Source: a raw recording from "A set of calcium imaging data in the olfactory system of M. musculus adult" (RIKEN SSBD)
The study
In vivo two-photon imaging of olfactory neurons at several stages, comparing activity during nasal airflow with activity during odors at several dilutions. This is one trial of many in a concentration series that also has blank trials and guaiacol-mixture trials; it was not picked for what it shows and may be uneventful.

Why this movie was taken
It is the trial labelled as a mixture containing acetophenone, 1:100 (name and dilution inferred from the file label; proportions unknown). A living, tracheotomized adult mouse is given artificial sniffs, about one per 0.6 s (inferred). GCaMP3 (brighter when calcium rises) is in mitral/tufted cells of the olfactory bulb, probably their dendrites in glomeruli (inferred). Both panels show the same 509 x 24 µm strip, 0.66 µm per pixel. Top, gray: fluorescence, fixed contrast. Bottom: dF/F against the mean of 48-53 s, blurred by 4 µm; black no change, red +30%, yellow +80%, white +150% or more, blue -25%, cyan -50%. The 207 frames, each the mean of 3 scans, are 0.106 s apart, from 48.0 to 69.8 s of a 73 s recording. Odor times were not recorded; onset near 55 s is only inferred from sampled trials. Motion and bleaching are uncorrected.

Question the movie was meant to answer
Does fluorescence along the strip change around the odor period or with the sniff rhythm, and if so where, when and in which direction?

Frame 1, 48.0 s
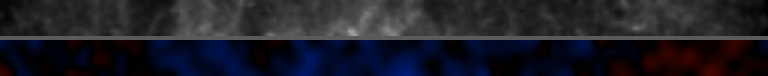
Mitral and tufted cells are the output neurons of the olfactory bulb. Each sends an apical dendrite into a single glomerulus, where its tuft collects input from sensory neurons carrying one odorant receptor, while periglomerular and other interneurons hold that input in check. Calcium enters as the tuft is depolarised and spikes travel into it, so GCaMP3 reports activity, though over a few hundred milliseconds and thus blunting each sniff. In other work, airflow alone can drive these cells, partly because sensory neurons respond to mechanical pressure, and an odor excites some glomeruli while suppressing others. This trial asks how an acetophenone mixture changes activity already being paced by artificial sniffs.

The cells are now in the presumed pre-odor state. Resting GCaMP3 fluorescence shows a hazy mesh with brighter patches and fine threads, probably dendritic tufts of several neighbouring glomeruli, although their borders are not clear. Calcium signal is slightly below its baseline mean through much of the middle of the strip and modestly above it in a patch toward one end. Glomeruli at different phases of the sniff cycle could produce this, but so could noise or slight tissue movement; one frame cannot separate them.

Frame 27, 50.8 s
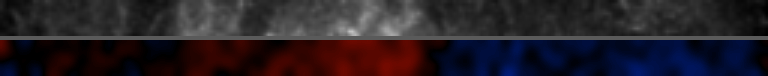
Mitral and tufted cells are already rhythmically active before the presumed odor, and neighbouring groups of dendrites follow different timing. Calcium in the middle group rises modestly at 48.4 and 49.0 s, falls below baseline by 49.4 s and is up again at 50.8 s. The group toward the far end is often opposite: it peaks near 49.4 s and is low at 50.3 and 50.8 s, though both are slightly raised at 49.0 s. These times fit a cycle of about 0.6 s, so airflow probably drives both groups at different phases.

The change of sign falls at a sharp, recurring edge, probably a border between glomeruli, while the dendrites stay in place. This makes noise or sideways movement, left open earlier, less likely, though pulsation in depth remains possible. Such phase offsets could come from differing sensory input or from local inhibition delaying one group; in other work, tufted cells fire earlier in the sniff than mitral cells.

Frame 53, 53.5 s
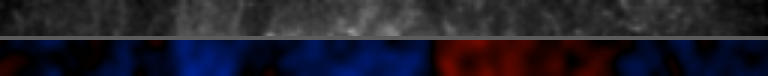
Airflow-paced activity continues, and the mitral and tufted dendrites now divide into more units than the two I described. Calcium in the middle group falls below baseline at 51.2 and 51.7 s, is modestly raised at 52.6 and 53.1 s, and is low again by 53.5 s. The far group and, faintly, the opposite end rise at 51.2 s, while the middle is low.

The far group also slides as a whole, its cycle average sinking from about 5% above baseline near 48 s to about 6% below by 53.5 s while it keeps swinging with the sniffs. Airflow drive to these glomeruli may be waning, though bleaching or slow tissue movement could contribute. This slide explains why, at 53.5 s, the dendrites beside the sharp border stand above baseline while those farther out stay just below it, although both are near a sniff peak. Different histories still suggest at least two glomeruli.

The groups are not strict opposites either: the middle peaks about 0.2 s after the far dendrites in a 0.6 s cycle. This fits staggered sensory drive better than simple mutual inhibition, though inhibition may still shape the timing. Nothing rises and stays up, so there is no sign of an odor response yet.

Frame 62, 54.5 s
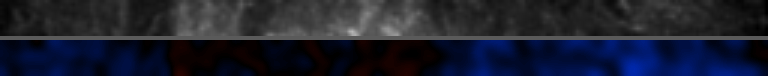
Airflow still paces the mitral and tufted cells, and nearly two cycles can now be followed in order. Calcium in the middle group is low at 53.5 s, raised at 53.7 and 53.8 s, fading by 53.9 s and low again at 54.1 s. It is back up at 54.3 s and near baseline at 54.5 s, so troughs come about 0.6 s apart, matching the inferred sniff rate. The rise takes less than 0.2 s and the fall longer, as expected if each sniff brings a brief burst of input followed by slower calcium clearance and indicator unbinding.

Dendrites just across the sharp border are highest when the middle is low, clearly at 53.5 s and weakly at 54.1 s. They probably peak earlier or later in the same sniff, but a repeating cycle alone cannot say which. The far dendrites only climb to near baseline at 54.1 s, then dip again. Response size therefore varies between sniffs, and nothing outlasts a cycle to suggest odor.

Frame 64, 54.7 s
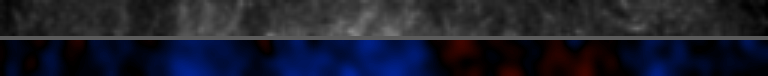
Mitral and tufted cells are between sniff-driven bursts in the middle group while the neighbouring glomeruli begin theirs, so the alternation now runs into a third cycle. Calcium in the middle dendrites slips from about baseline at 54.5 s to clearly below it by 54.7 s. This trough follows those at 53.5 and 54.1 s by the same 0.6 s.

Dendrites just across the sharp border do the reverse: they are low at 54.5 s, near baseline at 54.6 s and modestly raised at 54.7 s. The raised stretch spans roughly 120 µm in two patches, perhaps two glomeruli or one unevenly filled by its tufts. Farther out, calcium stays below baseline.

Most of the strip is low together at 54.6 s, which a depth shift might cause, but opposite changes across the border are harder to explain that way. The rise probably reflects fresh sensory input, though release from local inhibition could contribute. Its size matches earlier cycles, so it is not evidence of odor.

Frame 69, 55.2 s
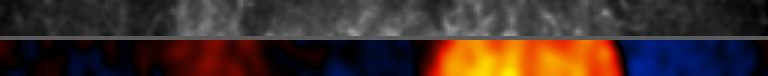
The mitral and tufted dendrites just across the sharp border have begun a strong calcium response, the first sign of odor. They finish an ordinary cycle, raised at 54.8 s and slightly low by 55.0 s. Calcium then turns up at 55.1 s and reaches roughly 50-70% above baseline at 55.2 s, far beyond any earlier sniff. A no-odor trial of the same strip shows only one rise of about 15% here at this moment, so switching or airflow alone would not account for it. The rise starts about 0.1 s sooner than their rhythm predicts; in other work, stronger odor input also shortens latency.

Fine processes brighten in place across about 120 µm with sharp limits on both sides, so tissue movement is unlikely. Both patches rise together, which favors one large glomerulus, or two with similar tuning. Acetophenone or another component probably activates their receptor, depolarising the tufts.

The middle dendrites show only their usual rise at 54.9-55.0 s and are back at baseline by 55.2 s. A neighbouring group, which until now rose and fell with the middle, breaks step: it turns up from about 3% to 11% as the middle falls, probably the first trace of its own odor response. The far dendrites stay low, but were low before the burst, so this is not evidence of inhibition by it.

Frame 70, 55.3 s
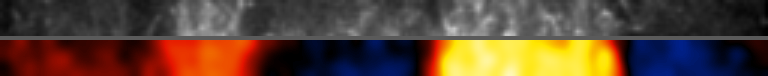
A second group of mitral and tufted dendrites joins the response, about 0.1 s after the first. This is the neighbouring group that has just broken step with the middle: its calcium climbs from roughly 10% to 40% or more above baseline across about 55 µm, and its tufts brighten in place. It is probably another glomerulus whose receptor binds a mixture component less strongly, so its sensory input builds later, though stronger local inhibition could also delay it. The dendrites between the two active groups stay at or slightly below baseline, which argues against excitation simply spreading through the tissue and favors separate sensory drive.

The first group reaches about 100% above baseline, but its climb is slowing, perhaps as the burst of input passes its peak while GCaMP3 catches up. Dendrites at the end beyond the second group rise about 10-15%. They have barely followed the sniffs until now, swinging by no more than about 5%, so this is probably the start of a third odor response. The far dendrites remain low without deepening, so odor-driven suppression is still unproven. Whether these responses outlast this sniff is not yet known.

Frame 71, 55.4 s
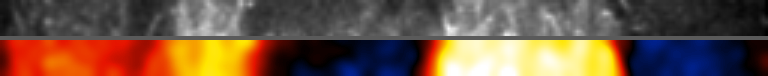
The third group of mitral and tufted dendrites, at the end beyond the second, now responds clearly: calcium climbs from about 10-15% to 30-45% above baseline over roughly 100 µm. The strongest signal lies well inside this group, with a weaker zone before the second group, suggesting its own sensory input rather than spillover.

The second group nearly doubles its response, to about 70%. The first reaches roughly 115-135%, but each step is smaller than the one before, so its input burst is probably past its steepest phase while GCaMP3's lag prolongs the rise. Stronger responders started earlier, as expected if higher-affinity receptors bring their targets to threshold sooner, though local inhibition may also set the order.

Dendrites between the active groups stay near or below baseline, but their usual trough was due about now. The far dendrites remain low without clear deepening, leaving suppression unproven.

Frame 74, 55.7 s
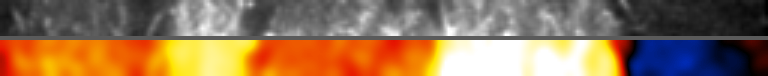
The middle group of mitral and tufted cells, quiet while its neighbours fired, now joins late. Its calcium is still at or below baseline at 55.5 s, reaches roughly 10-20% above it at 55.6 s and 40-50% by 55.7 s, almost evenly across about 120 µm. The low signal between the active groups was therefore a delay, not a lack of response.

This group's rise was due at about this time from its own rhythm, perhaps 0.1 s earlier, but it is now larger than the modest airflow responses. Odor probably adds to its sniff-driven input while largely keeping its late phase. Slower sensory drive or early inhibition recruited by the neighbours could set the lag.

Calcium in the first group reaches or exceeds the 150% display limit, the second nears 100%, and the third levels off near 50-60%. The far dendrites stay low for nearly a full cycle, making suppression more plausible, though their earlier airflow rises were also weak.

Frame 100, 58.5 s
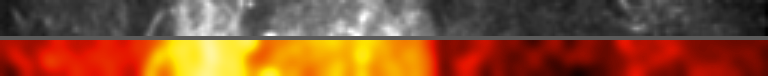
The responding mitral and tufted cells now diverge: the odor starts a shared response, but each glomerulus sustains it differently. Calcium in the first group falls from about 150% above baseline at 55.7-56.1 s to roughly 85% at 56.7 s, 35-50% by 57.5 s and 15-20% at 58.5 s. The third group climbs again after its pause, to about 70% at 56.1 s, then drops to about 30% by 57.1 s. The middle group peaks near 100% at 56.5 s and still reaches about 90% on each sniff, while the second peaks near 120% and later holds near 110%.

Odor ending everywhere at once would not readily explain one group collapsing beside a sustained one. Strongly driven sensory neurons probably adapt, or periglomerular inhibition cuts their transmitter release; mixture components with different time courses could also contribute.

The odor also moves activity within the sniff. The middle group's peaks fall almost half a cycle away from its airflow rhythm, and the second group's shift too, probably because odor brings them to threshold at another point in each breath. In other work, the time profile of mitral and tufted firing changes with odor concentration and adaptation (PMC4672005).

The far dendrites leave their low state by 56.0 s, then answer each sniff, with peaks of about 11% at 56.6 s, 16% at 57.2 s and 20% at 58.5 s. Any suppression was therefore brief, and a weak excitation is building slowly.

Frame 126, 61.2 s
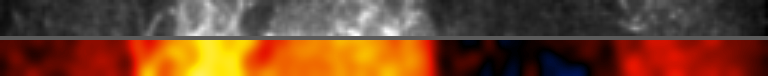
The mitral and tufted cells now keep the odor response mainly in the second and middle groups, while the far dendrites go on building theirs sniff by sniff. Calcium in the far group peaks at about 20% above baseline at 58.5 s, 25% by 59.6-60.2 s and 27% at 60.8 s, returning to 10-15% between. It rides on the airflow rhythm, peaking about 0.1 s later in the cycle than before odor. Rebound is unlikely, since the brief low period at onset ended about 5 s ago. Slowly growing sensory input, or local inhibition that gradually lets go, is more plausible.

The first group, the strongest starter, meanwhile sinks to baseline, with patches slightly below it by 60.8-61.2 s. Adaptation or inhibition could do this, and bleaching could add a little, but neither bleaching nor a shared depth shift explains the opposite change next door.

The middle group still swings strongly with the sniffs, between about 80% and 40%, with peaks slipping only from 88% to 80% by 60.7 s; the second holds peaks of 100-105%. The middle group's next peak, at 61.2 s, reaches only about 57%, the first clear sign that its drive is weakening.

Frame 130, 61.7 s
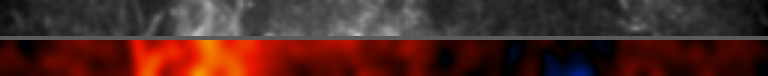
The mitral and tufted cells lose calcium in every group still responding, which probably means that odor drive is weakening or has ended about 6 s after the response began. The middle group falls first, from its weak peak of about 57% above baseline at 61.2 s to about 15% at 61.7 s. A sniff trough was due about now, but this one is well below the 35-40% troughs of the previous cycles.

The second group reaches only about 75-80% at 61.2-61.3 s, where earlier sniffs gave 100%, then drops to about 40%. The far dendrites peak near 25% at 61.3 s and sink to about 10%, so their response also fades. These staggered declines fit each group's last burst running down by clearance and indicator unbinding, at its own sniff phase.

The first group stays near baseline, which argues against a depth shift dimming everything. One weak sniff could look similar; if odor has gone, the middle group's next rise should be small.

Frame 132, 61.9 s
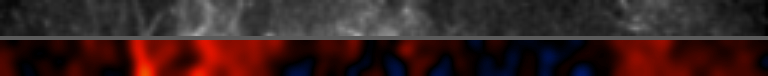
Calcium keeps draining from the responding mitral and tufted cells, as expected if the odor drive has weakened or gone. The middle group sinks from about 15% above baseline to near zero, with small patches just below it. It has lost the raised level that odor maintained between sniffs, but its trough is still due, so the test of its next rise has not come.

The second group falls from about 40% to roughly 20%, and unevenly: a narrow process at its outer edge and a central band stay at about 25-35%, while tufts between them drop to about 10%. Neighbouring tufts may receive different input or clear calcium at different rates, though relative change is also exaggerated where resting fluorescence is dim.

The far dendrites nearest the first group climb again, from about 8% to 14%, one sniff after a peak of about 25%. Their response is therefore probably weakening sniff by sniff rather than stopping outright. The opposite changes argue against a shared depth shift as the sole cause.

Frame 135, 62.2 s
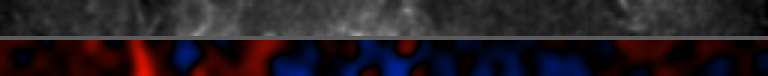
The mitral and tufted cells of the middle group now miss a beat: calcium slides from about baseline to a few percent below it, 10% or more in patches, with no rise since 61.2 s. That second exceeds one sniff, so the trough I called still due at 61.9 s no longer explains it. Odor drive has probably ended, leaving even the airflow response depressed by adapted sensory neurons or lingering inhibition. The far dendrites reach about 12% at 62.0 s, then fall below 5%, about 0.6-0.7 s after their last peak faded, so airflow probably continues.

The second group drains to about baseline, but a thin process about 10 µm wide at its outer edge keeps 20-30%. It now stands out where there was a dark gap before odor, and a compact bright spot appears in the middle group, while sideways movement is well under 1 µm. These structures may have entered the imaged plane through a slight depth shift, or they may be processes that stay active. The first group is only about 3% below baseline.

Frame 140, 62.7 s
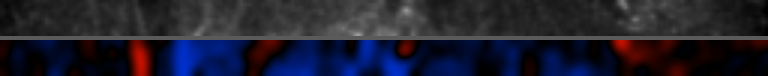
Airflow still drives some mitral and tufted cells while the glomeruli that carried the odor response fall below their resting activity. Calcium in the far dendrites drops to baseline at 62.3 s, rises to about 10-12% above it at 62.5-62.6 s and fades by 62.7 s, again in step with the sniffs. Successive peaks of about 25%, 12% and 10% show their odor response running down sniff by sniff.

The middle group sinks from about 5% to 8% low, twice that in places, with no clear rise for 1.5 s although sniffs continue. The second group joins it, sliding to about 12% below baseline and nearly 20% in places. Adapted sensory neurons, lingering local inhibition or after-hyperpolarization could silence these recently active tufts; bleaching alone would not produce so quick a fall.

The second group's outer process holds near 20% while its tufts drain, which makes slow calcium clearance less likely. The same process appears after odor in other odor trials of this strip but not in a no-odor trial, so the imaged plane probably shifts slightly in depth after strong activity, perhaps with a change in local blood volume. Persistent input to that process is the alternative. Such a shift could add to the dimming of the tufts.

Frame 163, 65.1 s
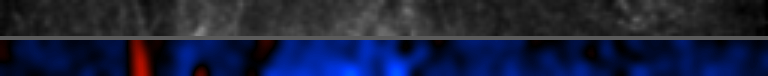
The mitral and tufted cells of the middle group fall deeper into the post-odor depression, while the second group begins to stir. Calcium in the middle tufts goes from about 8% below baseline to about 14% below, and 20% in places. Their usual swing with each sniff is almost absent, now for almost 4 s. Lingering granule or periglomerular inhibition, or adapted sensory neurons, could keep them from answering airflow.

The second group reaches its lowest level, about 15% below baseline, near 63.0 s. Small sniff-timed bumps then lift it to about 8% below at 64.4 s and 4% below at 64.9 s, the first return of an airflow response there.

The far dendrites peak at only about 5% at 63.1 s, 4% at 63.8 s and 0-2% at 64.3 and 64.9 s. Their swing is close to its size before odor, so the odor response has run down and the ordinary airflow rhythm remains.

The first group sits about 5-7% low without any sniff rhythm, and the third about 4% low. A no-odor trial loses only 1-3% by this time, so bleaching is a small part; a slight depth shift may add to local suppression. The outer process stays near 15-20% while its neighbours begin to swing, which still favors a structure brought into the plane.

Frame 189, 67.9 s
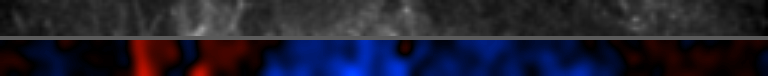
Airflow again drives the mitral and tufted cells beside the middle group, whose own depression persists. The second group's tufts now swing with every sniff: peaks rise from about baseline at 65.6 and 66.2 s to about 7% above it by 67.5 s and the troughs climb from about 11% to 5% below. This marks recovering responsiveness to airflow. The peaks come about 0.1 s after those of the far dendrites rather than 0.2 s as before odor, so the recovered response may arrive earlier in the sniff or come from a different mix of dendrites.

The middle group stays about 10-14% low, 20% in places, with hardly any rhythm while its neighbour swings. With airflow evidently continuing, this points to local causes such as adapted sensory neurons or lingering inhibition. The first group also has no rhythm and stays about 7% low, so loss of the airflow response is not confined to one glomerulus.

The far dendrites keep a small regular swing around baseline, with peaks of a few percent, which is their ordinary airflow response. The second group's outer process stays near 15-20% with little swing of its own, so it probably reflects a slight change in the imaged depth more than activity.

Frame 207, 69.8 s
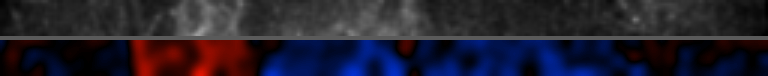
Airflow now clearly paces the second group of mitral and tufted cells, and its swings ride on a rising level while the middle group stays depressed. Calcium in the second group's tufts peaks at 68.0, 68.6, 69.2 and 69.8 s and lies below baseline between, the same 0.6 s cycle as before odor. Peaks grow from about 7% to 12% above baseline and troughs rise from about 6% to 2% below, probably as sensory neurons recover from adaptation or inhibition wanes.

The far dendrites swing by about 4-5% and lead the second group by about 0.1 s, so ordinary airflow responses remain there. The middle group stays about 7-13% low, more than 8 s after its last odor-driven burst, but a faint sniff rhythm of about 2% has returned, roughly a quarter of its size before odor. The first group stays about 7% low with no rhythm at all. A depth pulse would not spare these neighbours, so a local loss of drive is likelier, though a slight depth shift may add to the steady deficit.

The second group's outer process stays near 15%, with small changes at most, so a structure brought into the plane probably explains most of it.

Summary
Mitral and tufted cells collect sensory input in glomeruli through their dendritic tufts, while local inhibition shapes that input. From 48 to 55 s, airflow probably paced them: calcium in neighbouring groups, likely separate glomeruli, rose modestly every 0.6 s at different phases. From 55.1 s, the group across the sharp border responded strongly, followed by the second (55.2-55.3 s), third (55.3-55.4 s) and middle (55.6-55.7 s) groups, probably as mixture components activated different receptors. The first group reached about 150% above baseline but was back near baseline by about 61 s; the third also declined early. The second and middle groups kept sniff-locked peaks near 100% and 80% until 60.7 s, with those of the middle group almost half a cycle away from its airflow rhythm. The far dendrites were low at onset, then answered each sniff more strongly from 56.6 s, to about 27% at 60.8 s. All fell from about 61.2 s. Afterwards the middle group stayed about 7-15% below baseline and nearly lost its rhythm, the first group lost its rhythm entirely, and the second group's swings returned and grew. Sensory adaptation, lingering inhibition or both could explain this.

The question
The movie answers most of it. Fluorescence changes with a 0.6 s rhythm matching the inferred sniff rate: the middle group is low at 53.5, 54.1 and 54.7 s and raised between, while dendrites across the border are nearly opposite. Large increases begin at 55.1-55.7 s in four groups and end at different times, as 58.5 and 62.2 s show. Decreases are brief and uncertain in the far dendrites at onset, but lasting in the middle group from 62.2 to 69.8 s. A no-odor trial of the same strip shows steady rhythms throughout, a single rise of about 15% near 55.3 s in the first and far groups, and a rise to about 20% in the third; the much larger responses here are therefore odor-driven, but valve switching or residual odor may add a little. One trial cannot identify the effective component. Bleaching is small, since the no-odor trial loses only 1-4%. After odor, however, new fine structures appear in several groups, as in other odor trials, probably through a slight depth shift, so the exact depth of small decreases is uncertain.

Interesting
1. The strongest, earliest group fades while its neighbours stay high (55.7-58.5 s), and odor moves the middle group's peaks within the sniff. Strong drive may bring faster adaptation or presynaptic inhibition, and odor and airflow may reach threshold at different points in the breath. The divergence and the shift are clear, their cause unknown. Imaging sensory terminals with logged sniffs and blocking GABA-B receptors across concentrations would separate these.

2. The middle group loses most of its airflow response for about 8 s after its last burst, while the second recovers. At 1:900 and 1:8100 the middle group responds less and regains its rhythm within about 2-3 s, so the after-effect probably grows with the response. I am confident of the lost rhythm, less of the depth of the deficit. A calcium-independent reference fluorophore and simultaneous imaging of sensory terminals would test it.

3. The far dendrites build a response slowly, over about 5 s, after an early low period. At 1:900 and 1:8100 they do not rise and dip slightly instead. In other work, some mitral and tufted glomeruli are suppressed at low and excited at high concentration (PMC11908152), which would fit a low-affinity receptor opposed by inhibition from its neighbours. Each dilution was seen in one trial, so repeats with logged valve times and the components given separately are needed.

